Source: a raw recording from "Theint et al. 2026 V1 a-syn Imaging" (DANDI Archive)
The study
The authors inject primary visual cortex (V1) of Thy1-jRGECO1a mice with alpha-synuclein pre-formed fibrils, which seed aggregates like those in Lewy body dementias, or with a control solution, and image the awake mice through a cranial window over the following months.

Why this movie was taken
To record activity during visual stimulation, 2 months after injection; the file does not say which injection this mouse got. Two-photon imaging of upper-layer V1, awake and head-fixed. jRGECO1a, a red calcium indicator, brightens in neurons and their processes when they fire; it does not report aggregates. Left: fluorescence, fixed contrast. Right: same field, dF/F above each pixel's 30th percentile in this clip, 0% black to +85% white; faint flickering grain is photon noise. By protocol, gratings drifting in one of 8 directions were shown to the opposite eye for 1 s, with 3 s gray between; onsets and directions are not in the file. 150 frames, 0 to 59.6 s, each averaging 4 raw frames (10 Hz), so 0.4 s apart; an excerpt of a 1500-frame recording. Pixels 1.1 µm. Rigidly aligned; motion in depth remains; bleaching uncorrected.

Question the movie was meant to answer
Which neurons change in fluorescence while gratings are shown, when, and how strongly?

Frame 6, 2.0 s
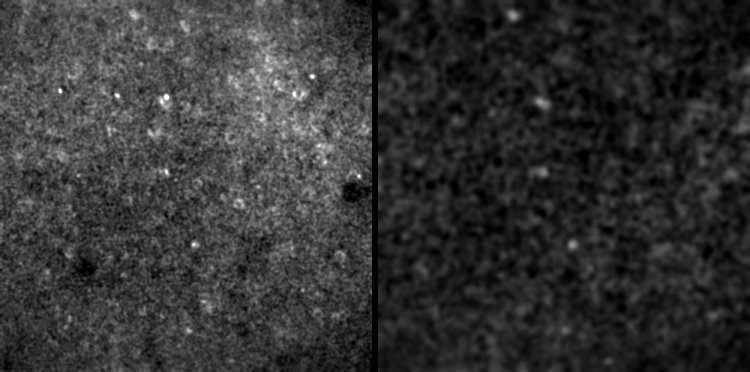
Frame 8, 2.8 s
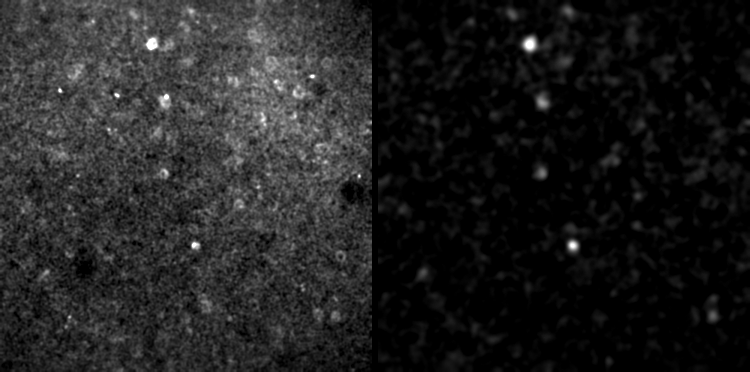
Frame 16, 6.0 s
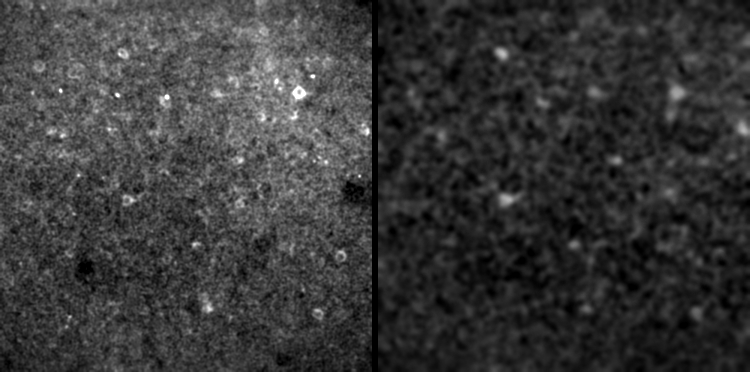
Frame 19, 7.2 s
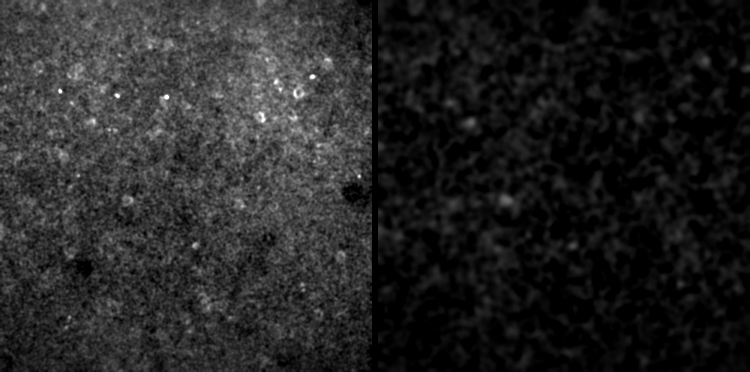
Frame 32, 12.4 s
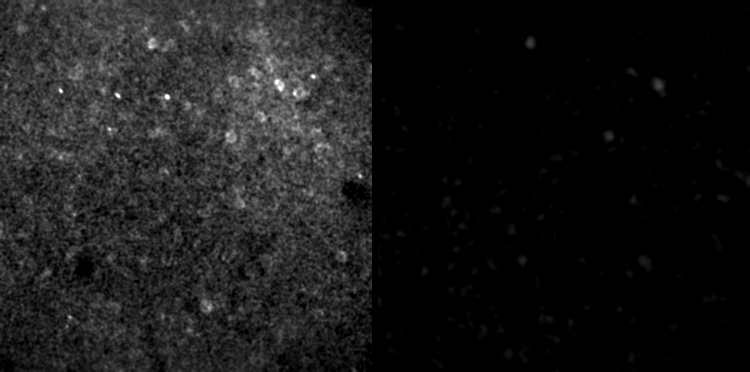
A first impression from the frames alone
A second ensemble of at least four neurons fires in the gaps, as neuropil climbs, and mostly does not follow the 32 s sequence. Seen: besides the two gap cells in the summary, the margin neuron is raised at 13.6, 20.4 and 57.6 s, outside the group peaks, and the field-edge cell at 28.8, 45.6, 49.2 and 52.8-53.2 s. Most of this firing falls about 0.4-1.6 s into the 4 s cycle (counted from 0 s), when neuropil is rising, whereas groups peak near 2.4-2.8 s. Only some episodes have a partner 32 s later (9.2 and 41.2 s for the vessel cell); 13.6 and 20.4 s have no obvious partner at 45.6 and 52.4 s. Inference: these cells follow the cycle but not the direction, as expected for gray-screen drive, anticipation of a regular stimulus, or release from suppression. If the groups are grating-on responses, a simple offset response should come soon after them, earlier than most of this firing.

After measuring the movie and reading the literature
Three V1 neurons fire during gray, between gratings
While most active visual-cortex cells in this one-minute clip answered particular moving stripes, three of 169 examined cells were confirmed to fire only in the blank gray screen between stripes, with no sign of direction preference, a kind of cell other laboratories have already described.

Not testable here: grating times, running, pupil, omitted gratings and the other 900 raw frames are not available, so mechanism stays open. Tests that came out against the finding are the ensemble test, the late-gray test, and repetition in two of three testable movies.

Most visible firing answers the gratings. Activity repeats after 32 s, eight 4 s trials, only at 2.0-2.8 s of each cycle (r 0.53-0.66), placing the grating response there.

Against that clock the first reader's cells hold up unequally. The soma above the vessel is the best: eight transients of 39-60%, none in 15 response windows. The central soma fires at 0.8, 4.8, 8.8 and 12.8 s, then nearly stops. The margin cell also avoids the response window but is spread over gray. The edge cell fires once in a grating response and should be dropped. Neuropil correction changes little.

Choosing cells on half the cycles and counting on the rest gives 38 gray onsets against 3 in the response window, where chance is 2:1 (p=0.0001); without the three named cells, 18 against 3, p about 0.05. So avoidance of the grating response is real in this clip, but rests on few cells: single-cell values are p=0.04, 0.06 and 0.13, and gap-locked ROIs barely exceed background discs (10/169 vs 24/600).

Gap firing shows no direction repeat, and the neuropil does climb from 0 to 2 s. The four cells are not an ensemble (p=0.4). Eleven cells chosen afterwards show weak co-activity. Late-gray preference is not significant on held-out cycles (24 vs 14, p=0.14).

The likeliest biology is ordinary: V1 cells that prefer gray, or are suppressed by gratings and recover. Simple off responses are too early. Anticipation is poorly supported, since the two phase-locked cells peak about a second before the response and weaken with repetition. Arousal cannot be excluded.

Of three other grating movies that could be anchored, one shows the same avoidance (74:9) and two do not (21:9, 7:6). The one that does has a less certain anchor. The spontaneous movie has no 4 s locking.

The source paper could not be read. The nearest opened paper already reports V1 layer 2/3 neurons preferring interstimulus periods during drifting gratings (PMC11015011). Another finds stimulus-inhibited neurons ramping through gray as relaxation, not prediction, in PM and PPC (PMC13496207). Little is left as new.

Averaging limits timing to 0.4 s but cannot make single somata fire at one phase; a 15-cycle excerpt could exaggerate regularity or fading. Injection type is unknown, so nothing here bears on alpha-synuclein.

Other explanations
1. Arousal or running coupled to the cycle: about 14%. For: vessel and central cells fire mostly before 28 s and then nearly stop; gap firing correlates with neuropil. Against: regular 4 s timing in the first 24 s. No running or pupil record; not testable here.

2. Delayed off or rebound response: about 8%. Firing at 0.4-1.6 s is roughly 1.4-2.8 s after the inferred grating end, later than a simple off response; a slow rebound cannot be told from recovery.

3. Sparse spontaneous firing that happens to miss the gratings: about 7%. For: checks single-cell p-values, failure in two movies. Against: held-out 38:3.

4. Anticipation: about 3%. Vessel and central cells peak at 0.7-0.8 s, a second before the response, and weaken with repetition; late bias not significant held-out. Needs omitted or jittered gratings; not testable here.

5. Artefact: about 3% for the vessel and central somata, higher for the edge cell. Neuropil choice has no effect. Light leak is only weakly tested, as vessel pixels clip at the display floor: cycle swing is 9% in mid field, 12% in the bright area, 11% in the dark corner, 5-8% at vessels. Leak could distort the neuropil cycle but not light up single somata. Processing: averaging 4 raw frames limits timing to 0.4 s and cannot create cell-specific firing locked to one phase; the right panel's per-pixel baseline was not used for the measurements; the 60 s excerpt (15 cycles) could make sparse firing look regular or make it seem to fade, and this is the main processing-related doubt.

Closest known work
Nearest: PMC11015011 (opened in passages): awake mouse V1 layer 2/3, two-photon, drifting gratings in 8 directions. It classes neurons by preference for interstimulus periods: 51 ± 8 (38%) of offsemble neurons and 45 ± 3 non-participants per ensemble. Same: V1, gratings, cells preferring the gap. Differs: 12 mice, random directions, running recorded, no late-gray timing seen in the passages read. Left as new here: only the 0.4-1.6 s timing of two cells, which did not generalise.

PMC13496207 (opened in passages): stimulus-inhibited neurons ramp up in the gray interval, also in naive mice; jittered intervals show relaxation from the stimulus, not prediction. Differs: areas PM and PPC, 0.2 s audio-visual stimuli, 0.5-2.5 s intervals, GCaMP8f.

PMC12094227 (opened in passages): visual-cortex firing ramps between images and through omissions, without a response at the expected onset. Differs: trained mice, spikes, natural images.

PMC4537103 (opened in passages): late V1 spiking after a brief grating flash, tuned like the early response. Differs: no direction repeat found here.

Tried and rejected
Four-cell ensemble: rejected, p=0.4. 32 s partners of gap cells, including 9.2/41.2 s: no repeat. Late-gray preference as a population property: not held up. Count of gap-locked cells vs background discs: little excess. The count rule of at least 3 gap cycles and at most 1 response cycle gives 15 ROIs and no background discs, but favours active cells. Split-half profile of the top 20 gap cells: later-gray activity above the response window, small and noisy. Motion in depth: template match slightly lower at 2.0-2.8 s (0.751 at worst vs 0.775), puncta not consistently cycle-locked. Light leak: weakly tested. Repeated frames: none, minimum frame difference 18.4. Not possible here: behaviour alignment, recorded stimulus times, full 1500 frames, omission or jitter.

